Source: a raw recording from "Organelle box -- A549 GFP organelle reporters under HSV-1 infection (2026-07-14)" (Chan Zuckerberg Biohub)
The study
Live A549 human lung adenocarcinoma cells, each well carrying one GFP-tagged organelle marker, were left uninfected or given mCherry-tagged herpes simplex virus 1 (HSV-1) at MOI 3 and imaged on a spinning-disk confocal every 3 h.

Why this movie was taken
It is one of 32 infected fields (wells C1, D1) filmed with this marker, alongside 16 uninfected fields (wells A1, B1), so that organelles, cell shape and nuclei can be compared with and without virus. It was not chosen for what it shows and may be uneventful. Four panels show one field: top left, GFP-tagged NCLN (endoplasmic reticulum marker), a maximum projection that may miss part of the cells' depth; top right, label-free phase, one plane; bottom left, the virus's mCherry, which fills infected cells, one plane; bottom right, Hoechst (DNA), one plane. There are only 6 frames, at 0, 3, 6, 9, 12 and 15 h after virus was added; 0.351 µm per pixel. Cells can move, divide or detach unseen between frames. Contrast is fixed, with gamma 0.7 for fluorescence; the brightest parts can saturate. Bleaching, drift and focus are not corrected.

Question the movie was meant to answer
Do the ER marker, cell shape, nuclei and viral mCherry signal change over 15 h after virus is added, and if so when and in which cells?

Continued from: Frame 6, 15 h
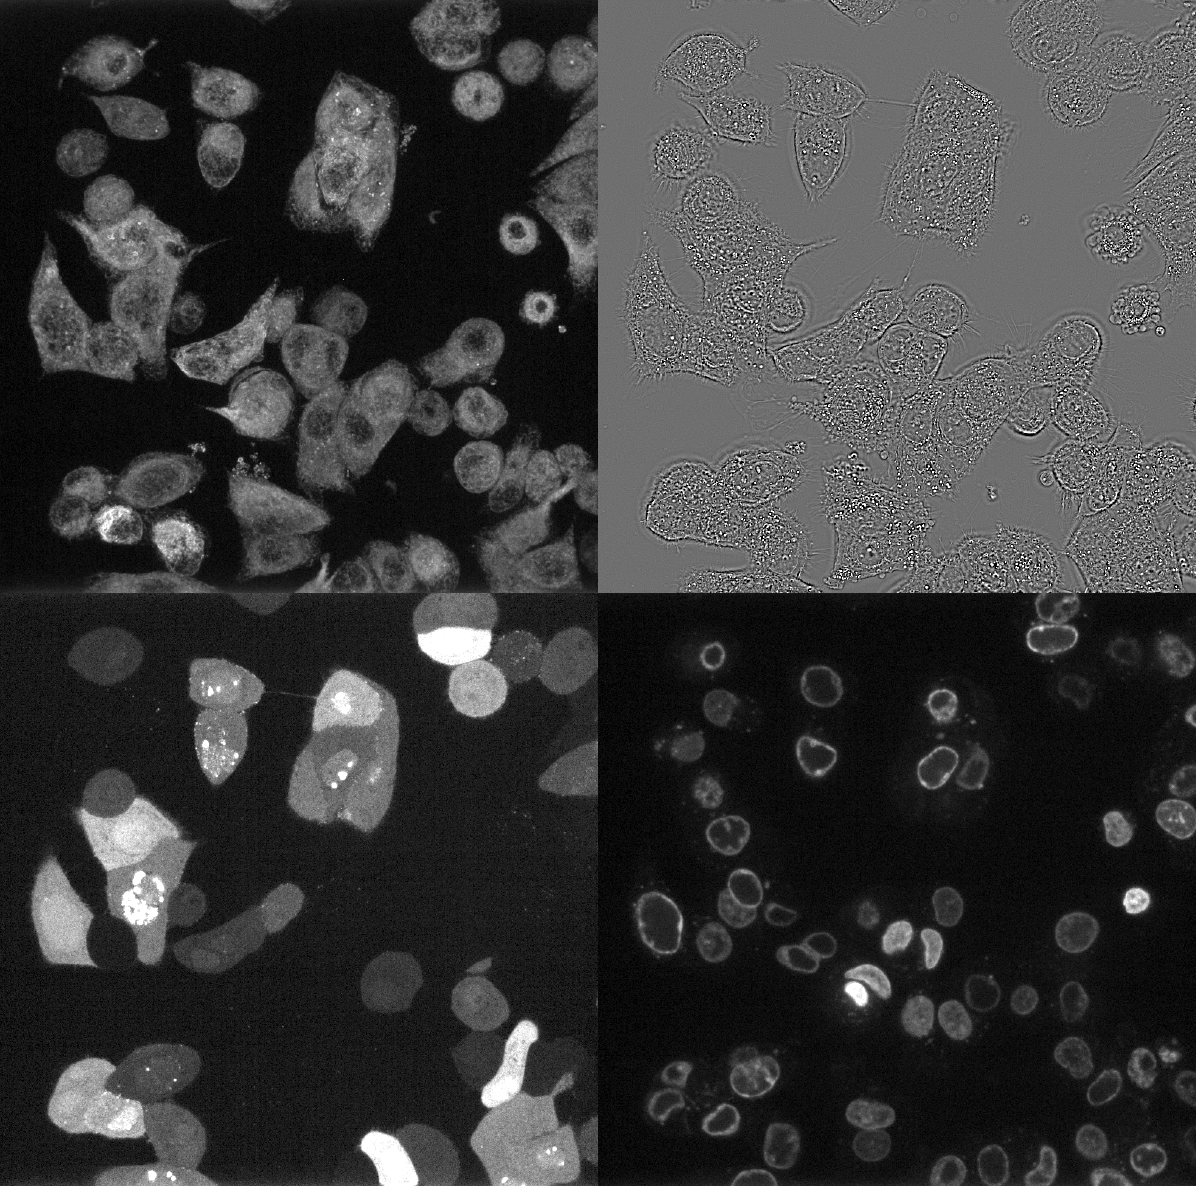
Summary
HSV-1 takes over these A549 cells from the nucleus, where it replicates its DNA, and uses the ER and nuclear envelope for viral glycoproteins and capsid exit, as known from other work. At 0 h the cells are spread, with textured chromatin, diffuse ER-resident NCLN and no viral mCherry. By 3 h one compact cell expresses weakly, a few others are barely positive, and the sheet loosens far beyond them. By 6 h about a dozen cells express, and several of these have Hoechst confined to a nuclear rim, probably because viral replication compartments push host chromatin outward; uninfected wells show no such rims. From 9 h mCherry deepens and spreads, reaching about two thirds of nuclei at 12 h and then levelling off, while a few cells pack NCLN to one side of the nucleus. At 12 and 15 h mCherry gathers in nuclear foci and late cells join, including one in the central cluster. Cells stay out of step, and nearly a third remain negative. The compact first expresser dwindles to a remnant by 9 h, but most positive cells are still present at 15 h.

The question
The movie answers this for all four features, most clearly for mCherry and nuclei. mCherry appears at 3 h, spreads by 6 h and deepens to 15 h. Strong Hoechst rims rise from none at 0 h to ten or more at 12 and 15 h, and from 6 h all the strongest are in mCherry-positive cells; the left-edge nucleus begins to clear at 3 h, before clear mCherry. Cell shape changes early and widely: the area covered by cells falls from 70% to 57% by 3 h and to 41% by 15 h, whereas uninfected fields gain cover, so retraction goes with virus exposure. Some rounded negative cells later turn positive, so they were probably infected below detection; others stay negative. NCLN changes less consistently: one-sided packing is seen from 6 h in a few cells, some before their reporter, and the upper-left cap persists to 15 h. NCLN also dims by about 40% overall, against 20 to 30% in uninfected fields over 15 h, so bleaching probably explains only part, though this cannot tell protein loss from ER thinning or changed cell geometry.

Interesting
1. A cell-in-cell structure may predate infection. An NCLN-outlined round body in the central cluster coincides with a very bright nucleus about 10 µm across, followed from 0 to 12 h; by 15 h that nucleus is smaller and lies in the curve of a crescent-shaped one. The crescent's brightness matches a different neighbour from the dim nucleus it touched until 9 h, so the host may have changed or the cells may merely press together. This could be entosis or engulfment of a dying cell. I have low to moderate confidence; z-stacks with membrane and lysosome markers would test it.

2. NCLN changes before detectable or strong mCherry in three cells: the upper-left cap at 9 h, a two-nucleus cell whose NCLN coarsens at 9 h before mCherry and paired Hoechst rims at 12 h, and a lower-left cell at 12 h. The upper-left cap dims but persists at 15 h. ER reorganisation may be an early infection step, or partly reflect rounding with an off-centre nucleus. I have moderate confidence in the order; frequent imaging with ICP4 or ICP8 staining and a second ER marker would help.

3. At 15 h a thin mCherry-containing thread joins the spindle cell to the upper cluster, where a thicker tail stood at 12 h. The thread itself is clear, but whether it is a retraction fibre or an open conduit is unknown. Photoactivating a cytoplasmic dye in one cell and tracking labelled capsids would show whether material crosses.

